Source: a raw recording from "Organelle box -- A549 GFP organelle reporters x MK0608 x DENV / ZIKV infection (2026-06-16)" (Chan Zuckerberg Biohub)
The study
Live human A549 lung adenocarcinoma cells carrying one GFP organelle marker and one mCherry virus reporter are filmed with or without dengue or Zika virus, and with MK-0608 (an inhibitor of viral genome replication) or DMSO vehicle.

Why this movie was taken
It is one of 16 fields of well C5 (Zika virus, DMSO), part of a collection comparing infection and drug arms; it was not chosen for what it shows. Top left: GFP-TOMM20 (mitochondrial outer membrane), a maximum projection that may miss part of the cells' depth. Top right: label-free phase, one plane. Bottom left: mCherry pAL17, a ZIKV translocation sensor; from general knowledge, such sensors are anchored in the endoplasmic reticulum and enter the nucleus when cut by viral protease. Bottom right: merge, GFP green, mCherry magenta. Spinning-disk confocal, 0.353 µm per pixel. Four frames, at 0, 6, 12 and 18 h after the first; filming began a few hours after virus addition, exact delay and dose not given. Gamma 0.7, fixed contrast; bright parts can saturate. No bleaching, drift or focus correction. Cells can move, divide or detach unseen between frames.

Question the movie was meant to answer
In Zika-exposed, vehicle-treated cells, do sensor location, mitochondria or cell appearance change over 18 h, and in which cells?

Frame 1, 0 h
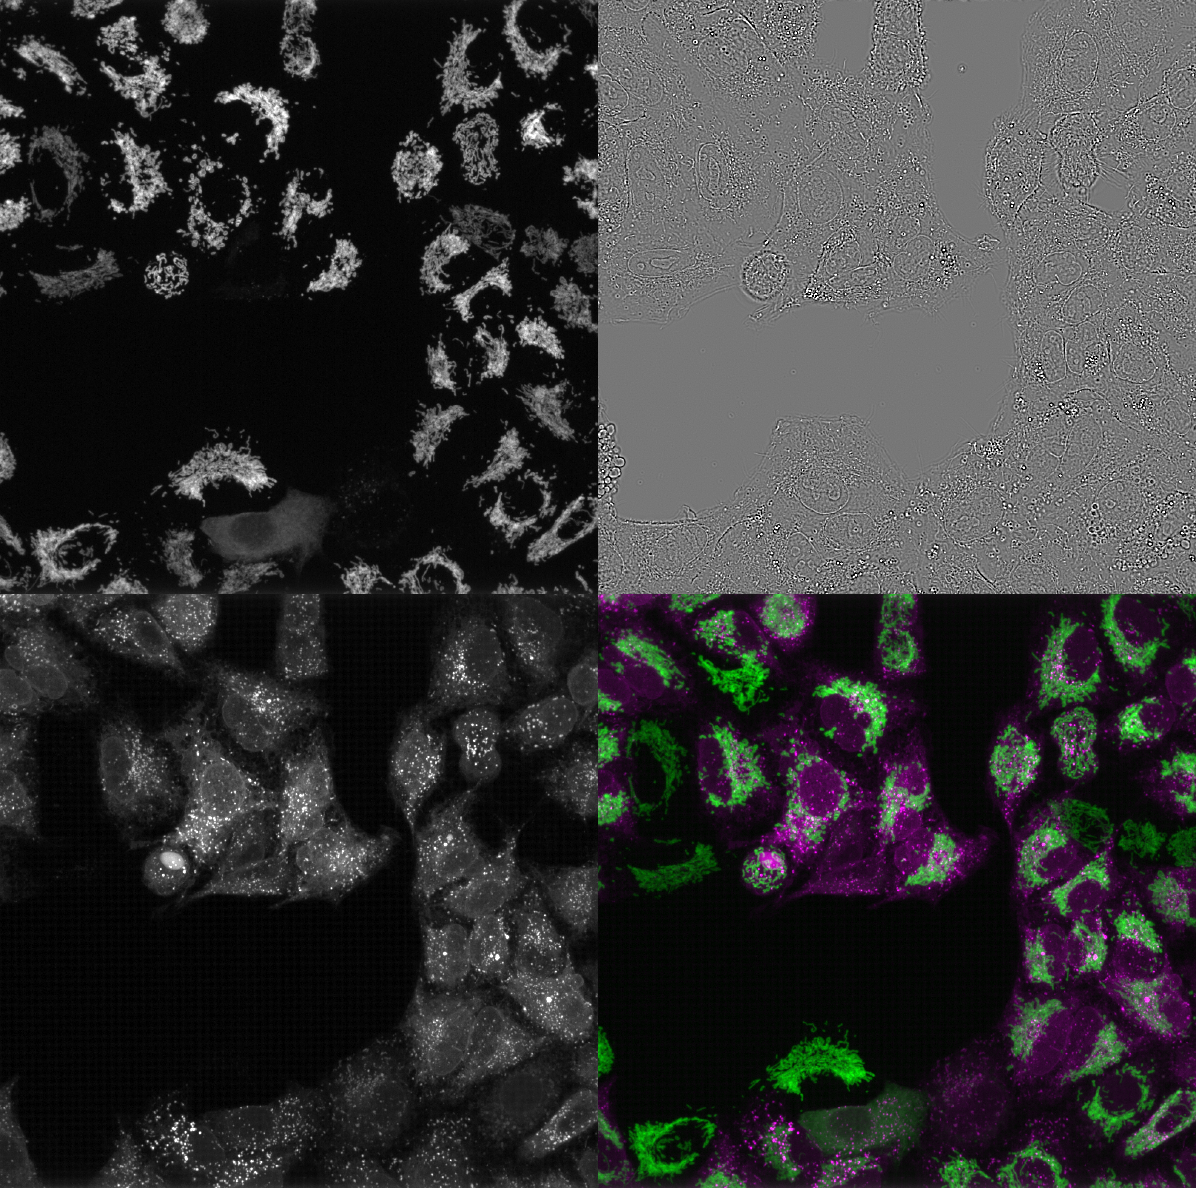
These A549 lung epithelial cells have been exposed to Zika virus without the replication inhibitor, so any virus that enters is free to multiply. Zika RNA is translated at the endoplasmic reticulum, where the viral NS2B-NS3 protease cuts the polyprotein. The sensor is probably cut by that same protease, freeing mCherry to enter the nucleus, as an ER-anchored reporter of related design does in dengue-infected cells (PMC12336820). A nucleus that becomes evenly brighter than its own cytoplasm would therefore suggest viral protein production. TOMM20 shows whether mitochondria, which supply energy and anchor antiviral MAVS signalling, change alongside.

For now most cells look healthy: they are spread in a patchy monolayer bordering open space, with thread-like mitochondria gathered beside or around the nucleus. The sensor lies in a diffuse haze with thin rims around many nuclei, as expected for ER and nuclear envelope, and in cytoplasmic puncta, perhaps aggregates or lysosomal mCherry. Several nuclei carry moderate signal, but uninfected fields show the same rims, puncta and faint nuclei, so this is the sensor's resting state. Expression is uneven; some cells with bright mitochondria, such as the one at the lower edge of the gap, have almost none and could not report infection.

One rounded cell at the gap edge holds a very bright, compact oval mCherry body off-centre, with mitochondria through the rest of the cell. This could be an aggregate or a condensed nucleus; it does not by itself indicate infection. Another cell has diffuse GFP, probably mislocalised TOMM20 reporter.

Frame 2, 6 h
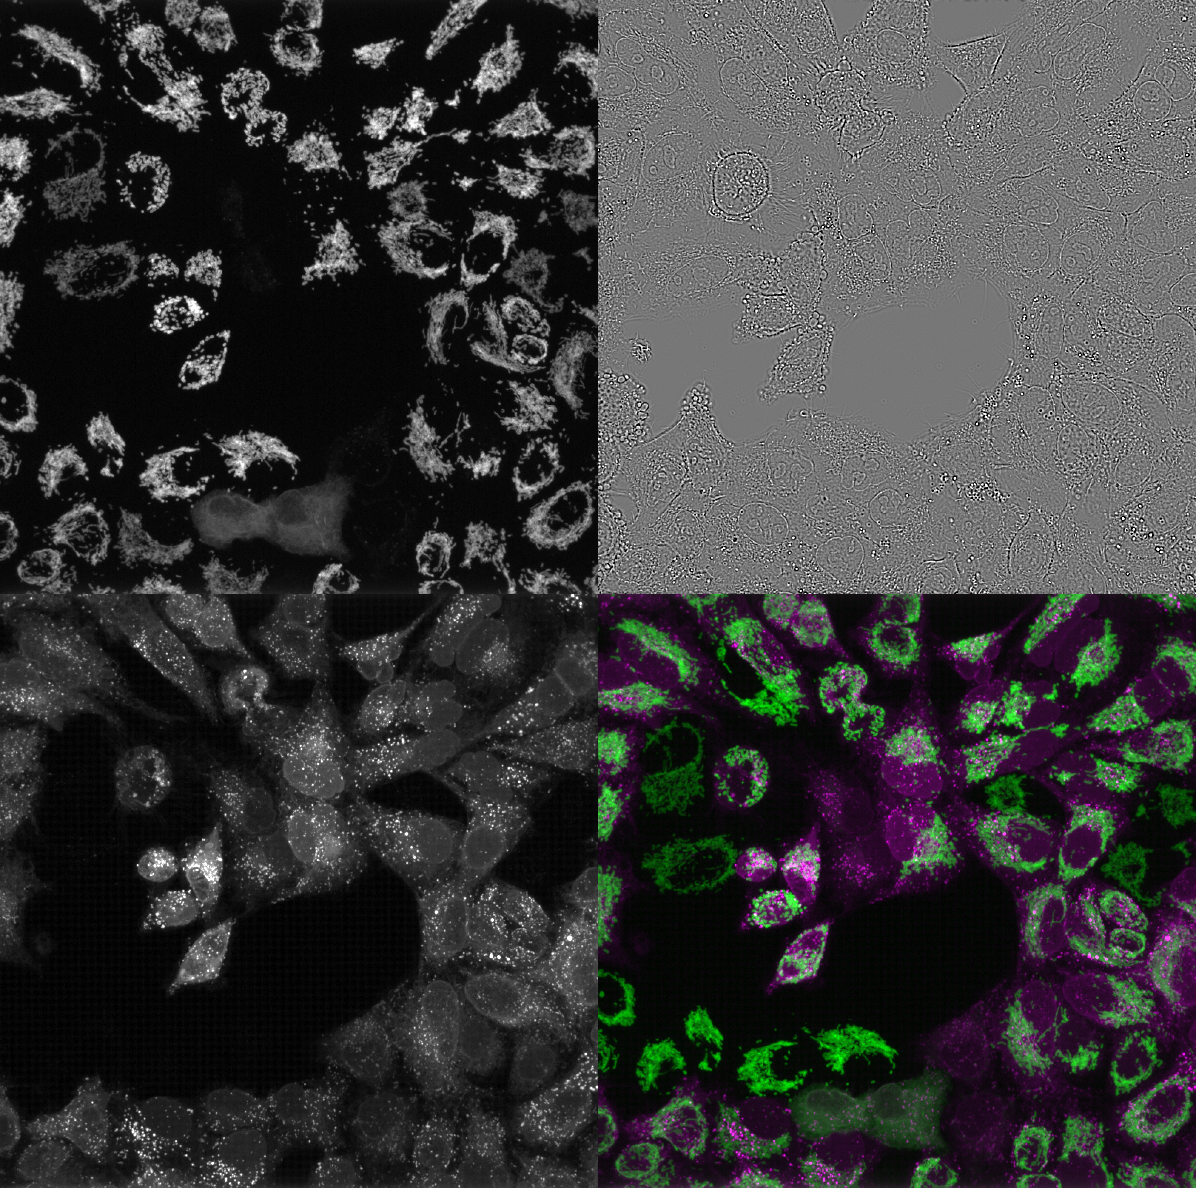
The population is still growing and moving, with no clear wave of sensor activation. Cells have spread into the open space, so the cell-free area of the main gap in view has roughly halved, from about 6,700 to 3,100 µm². The cell with diffuse GFP now appears as two joined lobes, each with its own nucleus; its nucleus has probably divided, but whether the two halves have separated is unclear. More cells with bright mitochondria and little sensor line the lower gap edge, by division or migration.

Another cell has rounded up with retraction fibres still reaching the surface, and its mitochondria and sensor are both pushed away from a cleared centre. This fits mitosis well, with chromosomes occupying the middle. A second cell above the gap has two lobes joined by a waist, each ringed by mitochondria, so it is probably finishing division.

Near the position of the rounded cell seen earlier, several compact cells now hold dense mCherry and crowded mitochondria. Some may be its daughters, though six hours is too long to trace them. Their thickness alone could concentrate the signal, so I would not call them infected.

Two adjoining cells above the gap have nuclei moderately brighter than much of their cytoplasm, but similar nuclei existed at 0 h and occur in uninfected cells. Any protease activity is therefore still hard to separate from baseline leak, and most mitochondria remain thread-like.

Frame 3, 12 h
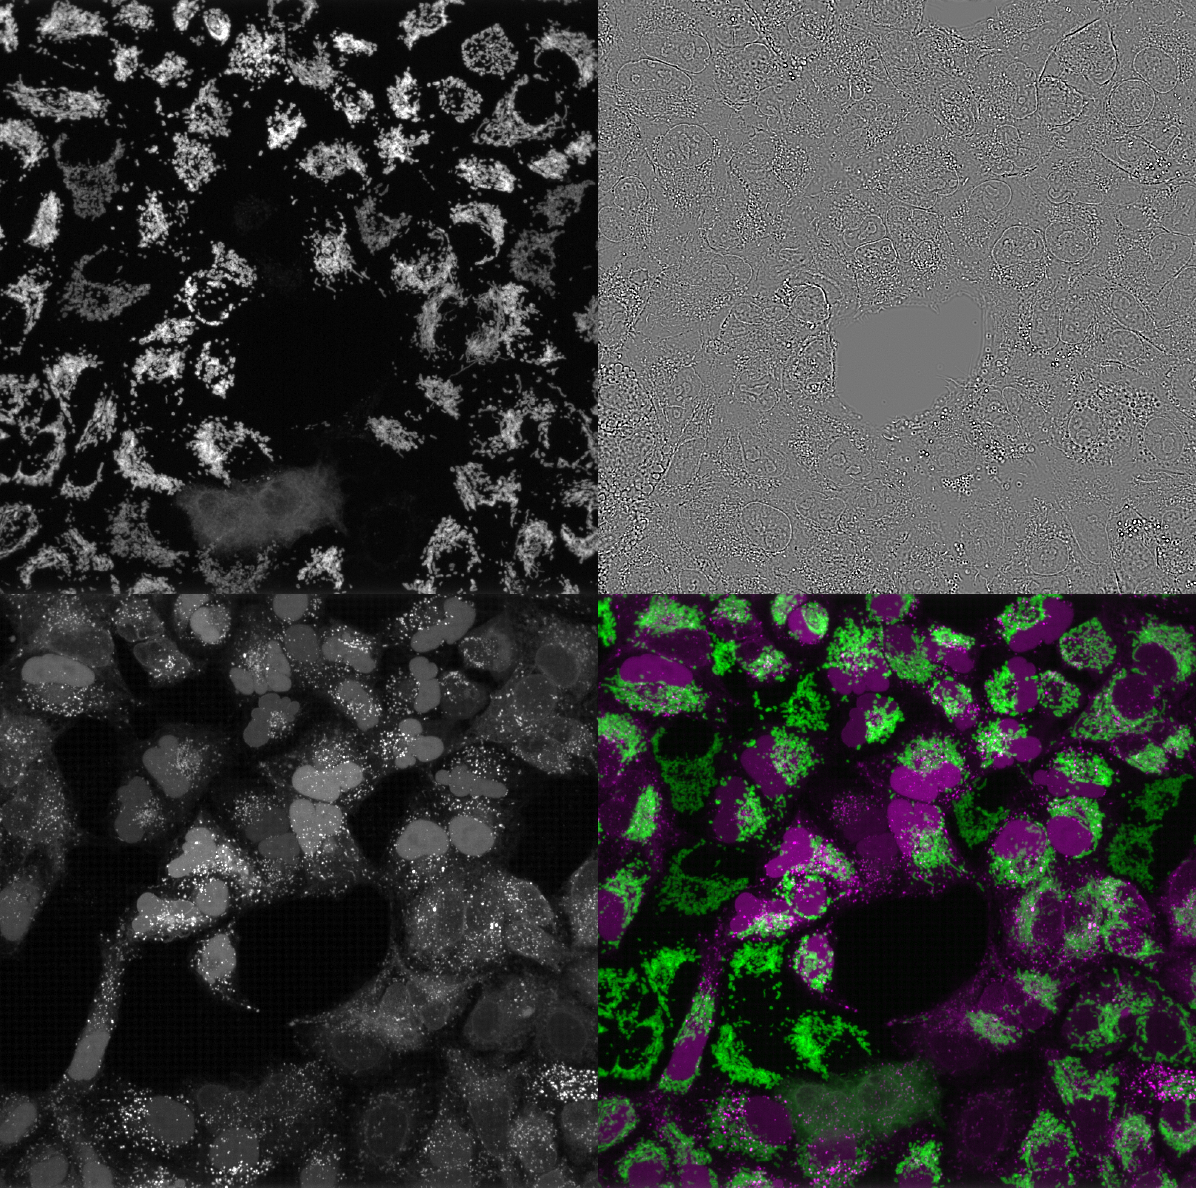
Between 6 and 12 h, viral protease activity has probably become widespread. In many cells across the upper field, around the gap and along the lower left edge, mCherry now fills the nucleus evenly, while the cytoplasmic haze and nuclear rim fade, as expected if NS2B-NS3 has released it from the ER. Uninfected fields show no such filling at this time, and Zika-exposed fields given MK-0608 show only a few filled nuclei, which supports a replication-dependent cause. The two cells above the gap are among the brightest, so their 6 h signal could have been early activation. Several compact cells at the gap edge have also converted, so infection is likely there.

Many converted nuclei are lobed or indented, with mitochondria packed into the hollow. In astrocytoma cells, Zika gathers ER into a compartment beside the nucleus and bends the nucleus into a bean shape (PMC8699624), which could cause this dent, but the ER is unlabelled here. Mitochondria have also changed form: in many cells of the upper field and gap edge they now look like short rods and dots instead of threads, which suggests fission or lost fusion.

Many cells at lower right and along the upper right edge keep dim nuclei with a visible rim, so infection is patchy or asynchronous; sensor-poor cells remain unreadable. The gap narrows to about 1,300 µm² as cells spread. Two adjacent cells near the site of the mitotic-looking cell of 6 h may be its daughters.

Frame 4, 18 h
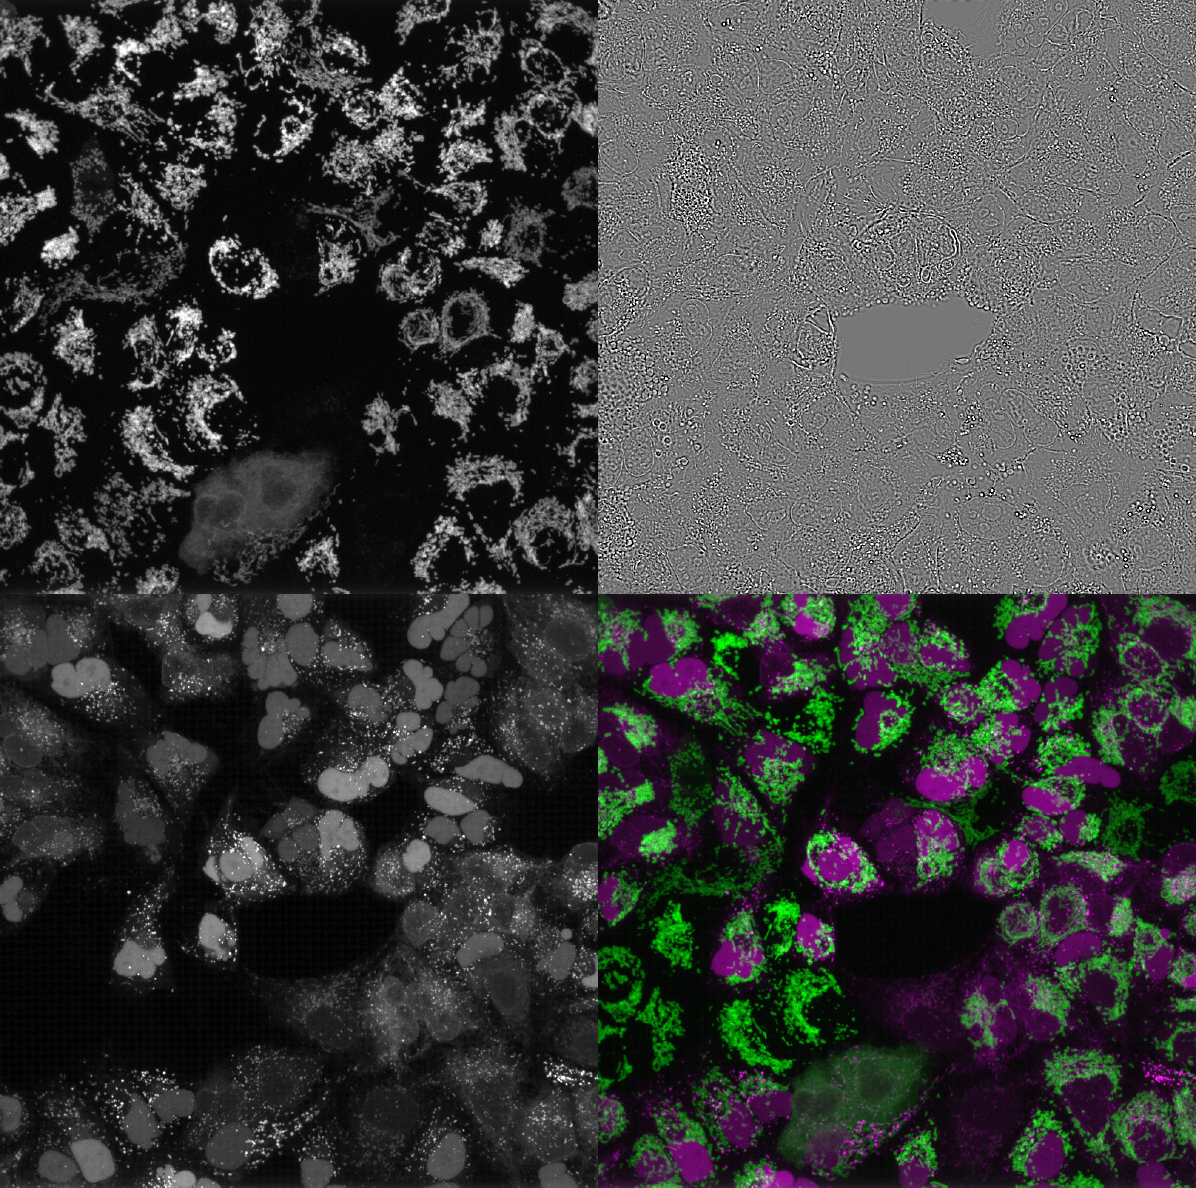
Sensor activation is still spreading while most cells that converted earlier keep or increase their signal. To the right of the gap and along the lower field, some nuclei that were dim or intermediate at 12 h are now clearly brighter than their cytoplasm. This favours asynchronous infection over a permanently resistant group; late viral entry, slow replication or secondary spread could each explain the delay. Other nuclei there and along the upper right edge stay dim, and the sensor-poor cells remain unreadable.

Among ten converted nuclei followed in the upper and central field, mCherry rises by about a fifth in the median, though a few dim. Release or new sensor synthesis may therefore continue in many cells; thicker, rounder nuclei could add to the rise. Puncta remain in converted cells, so they are probably a pool the protease does not readily free. Nuclei remain deeply lobed, some now almost segmented. In one, mitochondria ring a small clear space in the hollow, where a replication compartment could sit, though this is a guess.

Mitochondria are crowded beside the nucleus and remain largely short rods and dots in many converted cells, while longer threads persist in others. One sensor-poor cell left of the gap's upper edge has turned granular, with scattered mitochondrial dots and diffuse GFP, and is probably dying. Other cells keep closing the gap, to about 900 µm², so there is no widespread death. Two uninfected fields show no nuclear filling by 18 h, while MK-0608 fields with Zika show a later, smaller wave. This makes Zika replication the likely cause, although each condition comes from one well.

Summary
Zika virus translates its proteins at the ER, where its protease probably cuts the sensor and frees mCherry to enter the nucleus. At 0 h the A549 cells formed a patchy monolayer, with the sensor in puncta, a dim haze and nuclear rims, and only moderate signal in some nuclei, as in uninfected cells. By 6 h cells had moved into the gap and a few appeared to be dividing, but nuclear signal was still hard to tell from leak, even in two brighter neighbours above the gap. By 12 h many nuclei in the upper field, around the gap and at the lower left were evenly filled with mCherry, so viral protease activity had probably become widespread. By 18 h many of these had brightened further, and more nuclei to the right of the gap and along the lower field had converted, which fits asynchronous infection. Converted nuclei were often lobed, with mitochondria packed into the hollows. From 12 h many mitochondria were short rods and dots instead of threads. Cells kept closing the gap; one sensor-poor cell was probably dying at 18 h, but no widespread death appeared.

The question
Yes for sensor location, with less certainty for the rest. Many nuclei become brighter than their cytoplasm between 6 and 12 h, mainly in the upper field, around the gap and at the lower left, and more follow to the right and below by 18 h. Some nuclei stay dim, notably at lower right and along the upper right edge, and sensor-poor cells cannot report. A second field of the same well behaves alike. Two uninfected fields (one with DMSO, one with MK-0608) show no such filling, and two Zika fields with MK-0608 show it later and in fewer cells, so replication-dependent cleavage is the likely cause; each condition is one well. Mitochondria crowd beside lobed nuclei and become more fragmented than in the uninfected fields. This change is moderate, occurs in some sensor-poor cells too, and dot-like mitochondria also exist in a few uninfected cells, so it cannot identify infection cell by cell. Cell appearance shows spreading, crowding and occasional rounding. Six-hour gaps prevent tracing most cells.

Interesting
1. Converted nuclei are lobed or segmented at 12 and 18 h. In astrocytoma cells, a doughnut-shaped Zika compartment bends the nucleus beside it (PMC8699624), and in A549 cells Zika replication vesicles cluster on one side of the nucleus (PMC13288479), so pressure from such a compartment is plausible. Some could instead be multinucleate or overlapping cells; uninfected fields have occasional lobed nuclei, and nuclear filling makes shape easier to see. I am fairly sure of the shape but unsure of the cause. Staining DNA, lamin, ER and viral double-stranded RNA in infected and mock cells would test this.

2. Mitochondria shorten as the sensor converts. Zika fragments mitochondria in neural stem cells and SNB-19 cells by 24 h, with less mitofusin 2, whereas elongation was reported in Huh7 cells (PMC7785723). Direct viral action, stress or crowding could each explain it here; confidence in the change is moderate and in its cause low. Tracking single cells often, with a fission inhibitor and a mock arm, would show whether it precedes or follows sensor cleavage.

3. The diffuse-GFP cell has one nucleus at 0 h, two joined lobes with a nucleus each at 6 h, and at least two nuclear profiles within one apparently continuous body at 12 and 18 h. Failed cytokinesis is possible, with moderate-to-low confidence, though two touching daughters could look the same; its nuclei remain dim for mCherry. A membrane marker and faster imaging would show whether a boundary exists.

